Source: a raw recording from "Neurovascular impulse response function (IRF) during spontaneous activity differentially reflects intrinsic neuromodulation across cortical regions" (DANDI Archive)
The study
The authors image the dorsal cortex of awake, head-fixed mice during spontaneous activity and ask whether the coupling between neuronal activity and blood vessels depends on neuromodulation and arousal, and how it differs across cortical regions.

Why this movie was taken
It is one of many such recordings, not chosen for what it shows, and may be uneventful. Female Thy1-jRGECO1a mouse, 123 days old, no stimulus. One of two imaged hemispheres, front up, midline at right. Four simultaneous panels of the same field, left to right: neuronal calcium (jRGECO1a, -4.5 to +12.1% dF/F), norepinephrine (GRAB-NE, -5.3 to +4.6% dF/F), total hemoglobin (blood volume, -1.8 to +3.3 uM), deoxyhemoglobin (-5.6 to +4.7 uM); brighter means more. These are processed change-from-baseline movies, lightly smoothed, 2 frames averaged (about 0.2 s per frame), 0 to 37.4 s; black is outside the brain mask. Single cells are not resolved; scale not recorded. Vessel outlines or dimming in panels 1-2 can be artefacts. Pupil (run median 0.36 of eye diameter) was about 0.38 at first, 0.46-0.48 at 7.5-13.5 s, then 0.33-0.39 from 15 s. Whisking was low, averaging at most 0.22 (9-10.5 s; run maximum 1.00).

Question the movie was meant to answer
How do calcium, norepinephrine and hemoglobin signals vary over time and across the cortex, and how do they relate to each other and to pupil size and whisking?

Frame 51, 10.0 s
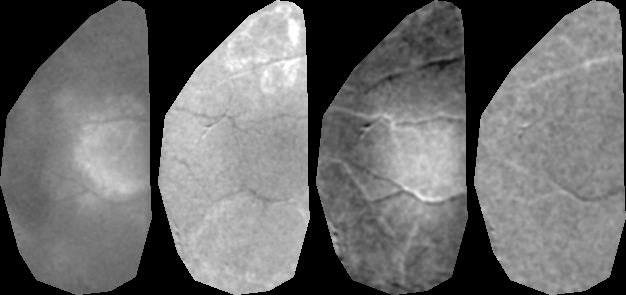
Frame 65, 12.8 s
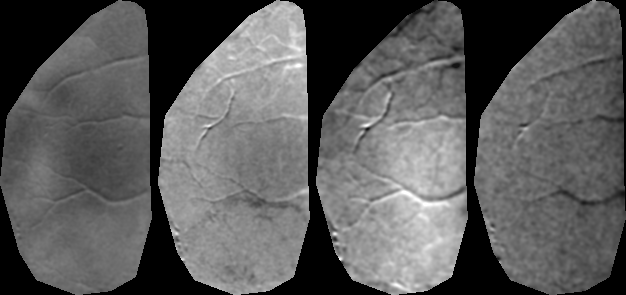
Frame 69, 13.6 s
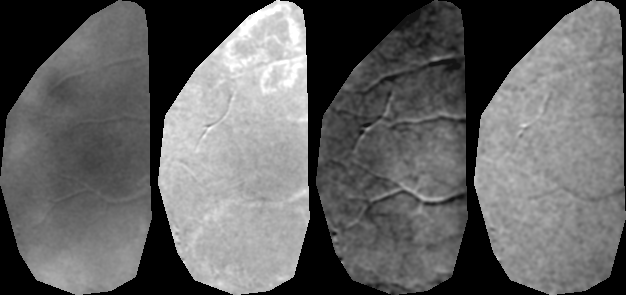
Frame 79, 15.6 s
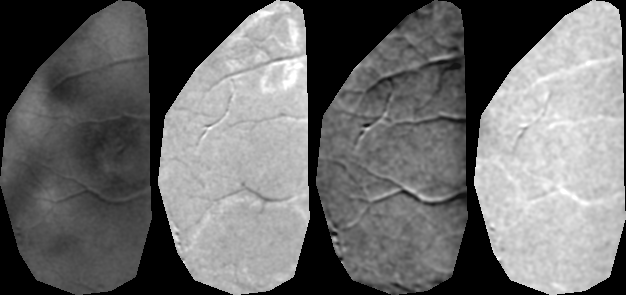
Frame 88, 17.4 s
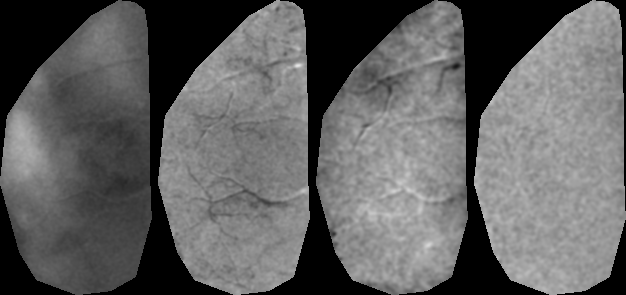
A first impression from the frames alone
The medial area has a concentric layout, with an active rim after the large event and suppressed rings around a less suppressed centre later. Frames: after the hemisphere-wide calcium collapse near 9 s, medial activity survives or revives as a C-shaped rim (9.6-10.0 s) rather than a uniform patch. Later the same area shows a dark annulus or arcs around a relatively brighter interior (15.6-18.0 s, 25.6 s, 34.0-36.2 s). The notes mention a rim once and a suppressed ring once, but not the recurrence at one site. Inference: the area may contain core and border populations that switch off and recover at different times, for example a limb representation ringed by dysgranular cortex, or surround inhibition. Absorption by the blood-filled core could hollow out the 9.6-10.0 s rim, but it is a weaker explanation at 15.6-16.0 s, when the area holds little excess blood.

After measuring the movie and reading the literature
Later dark ring largely mirrors the bright one
A patch of one mouse's cortex showed a C-shaped bright edge in one large burst of activity and a faint dark ring at the same place later, but the dark ring is largely the standing mirror image expected when images are measured against an average containing such bursts, so it does not show that centre and edge switch off at different times.

Not testable here: how the authors set the calcium baseline, and whether the same hemisphere repeats the pattern in another run. Both matter to the conclusion.

The first reader saw a C-shaped bright rim after a large activation of a medial patch (probably limb or trunk cortex by position, not registered to an atlas) and later a dark ring around a lighter centre. Both are present. The event shows the C in its plateau and its decay (maps match at r 0.81, null 0.33). In 62 of 62 late low-calcium frames, and in 15 of 15 low frames before the event, the pattern is inverted. The late ring is faint, about 0.3-0.5% dF/F.

The reader inferred core and border populations that switch off and recover at different times. The later ring does not show that. It is mostly a constant offset: the plain late average, inverted, has the event's shape as well as the low frames do (r 0.84), and subtracting that average cuts the mean inversion in low frames from -0.47 to -0.14. Such an offset is what follows when each pixel is compared with an average that includes bursts of this shape; pixels that burst more sit lower between bursts. Bursts filling 15% of the time would balance the area mean, and 17% the small-core contrast. The wider core needs 27%, and 45 of 62 low frames stay weakly inverted, so the account is incomplete. Averaging, display range and clipping add to it: two-frame averaging hides fast differences, and rim pixels clip in frames 39-45.

I first read both phases as one fixed map of signal strength. My own test went against that: late fluctuations have a stable map (r 0.87-0.91) that does not match the event map (0.37 against a null of 0.36), and the wider core swings as much as the rim. Only a small spot and streak swing less.

Blood is an unlikely main cause: core and rim hemoglobin differ by 0.3 uM or less, with no measurable linear effect, though one fall-minus-rise map correlates at -0.33.

What remains is one event in which the core fell behind the rim, from -0.23 at its start to about -2 late in it, without a lag between the two. Uneven neuronal activation, expression or optics could each do this.

The C was seen in none of five other movies, including this mouse's other hemisphere. High-low inversion in those movies is expected from mean subtraction and proves little. The record does not mention a ring; the paper was not found. The nearest paper opened, PMC7647397, concerns sources of wide-field signal, not rings.

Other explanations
1. One fixed amplitude map for both phases: about 10% as main cause. The small core has slope 0.80 over 170 frames (CI 0.75-0.86), but the a check tests above go against it.
2. Core and border populations switching off and recovering at different times: about 12%. For: within the one event the re-baselined wide-core deficit grew from -0.23 at frame 29 to about -1.8 by frame 35 and -1.05 to -2.28 over frames 45-53, even though rim calcium was by then falling, so it is not proportional to activity; and a weak inverted ring remains after re-baselining. Against: correlation peaks at zero lag (0.99; 0.92 for frame differences in frames 41-62), no quantity shows the rim recovering at another time, and the deficit already exists in the plateau.
3. Blood absorption: about 7% as main cause. Core-rim hemoglobin difference is -0.3 to +0.2 uM in frames 22-65; adding hemoglobin leaves the slope at 0.80 (coefficient -0.02, CI -0.15 to 0.13). Against dismissing it: the fall-minus-rise calcium map correlates -0.33 with the hemoglobin change, and frames 46-49 calcium correlates +0.42 with hemoglobin, the opposite sign.
4. Surround inhibition: under 5%. Values lie below a run baseline; suppression is not demonstrated.
5. Fixed expression or surface feature: explains a small spot near (120,147) and a streak (late amplitude low there; calcium noise z 2.4, other panels -0.4 and -0.3), not the whole ring (noise against amplitude r -0.17).

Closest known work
Nearest paper opened: PMC7647397 (passages), on sources of wide-field fluorescence. Same: what a wide-field pixel reports depends on optics, vessels and expression. Differs: no ring, no baseline imprint.
PMC6181368 (opened, passages): Thy1-jRGECO1a lines, with expression varying by line and region but similar between mice of a line. Same indicator; no ring, and it argues mildly against a line-wide expression cause.
PMC11177117 (opened, passages): four-channel system with these wavelengths and jRGECO1a; no ring.
PMC9243138 (opened, passages): barrel field and surrounding dysgranular zone respond differently to noxious input. Same core/border idea; differs in region, method and stimulus.
PMC12119086 and PMC7179949: not opened.
Left as new: only the C shape of one event in one hemisphere. No opened paper was found that states the baseline effect for this case; that explanation is arithmetic on the clip.

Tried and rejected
Single fixed amplitude map for bright and dark phases: my first reading, rejected by a check. Hand-placed discs missed the low core (slope 0.92). Whole-area gain model explained only 7% of late pattern variance. Half-to-half gain agreement including the event was no better than null (0.40 against 0.39). Counting turning points: small core lower at 25 of 35 late peaks and higher at 25 of 36 troughs, but the wide core only 20 of 35 and 17 of 36. Baseline fluorescence from noise was inconclusive beyond the spot. The hollow index did not separate movies. Hemoglobin terms in the late fit are positive (0.17), opposite to absorption.

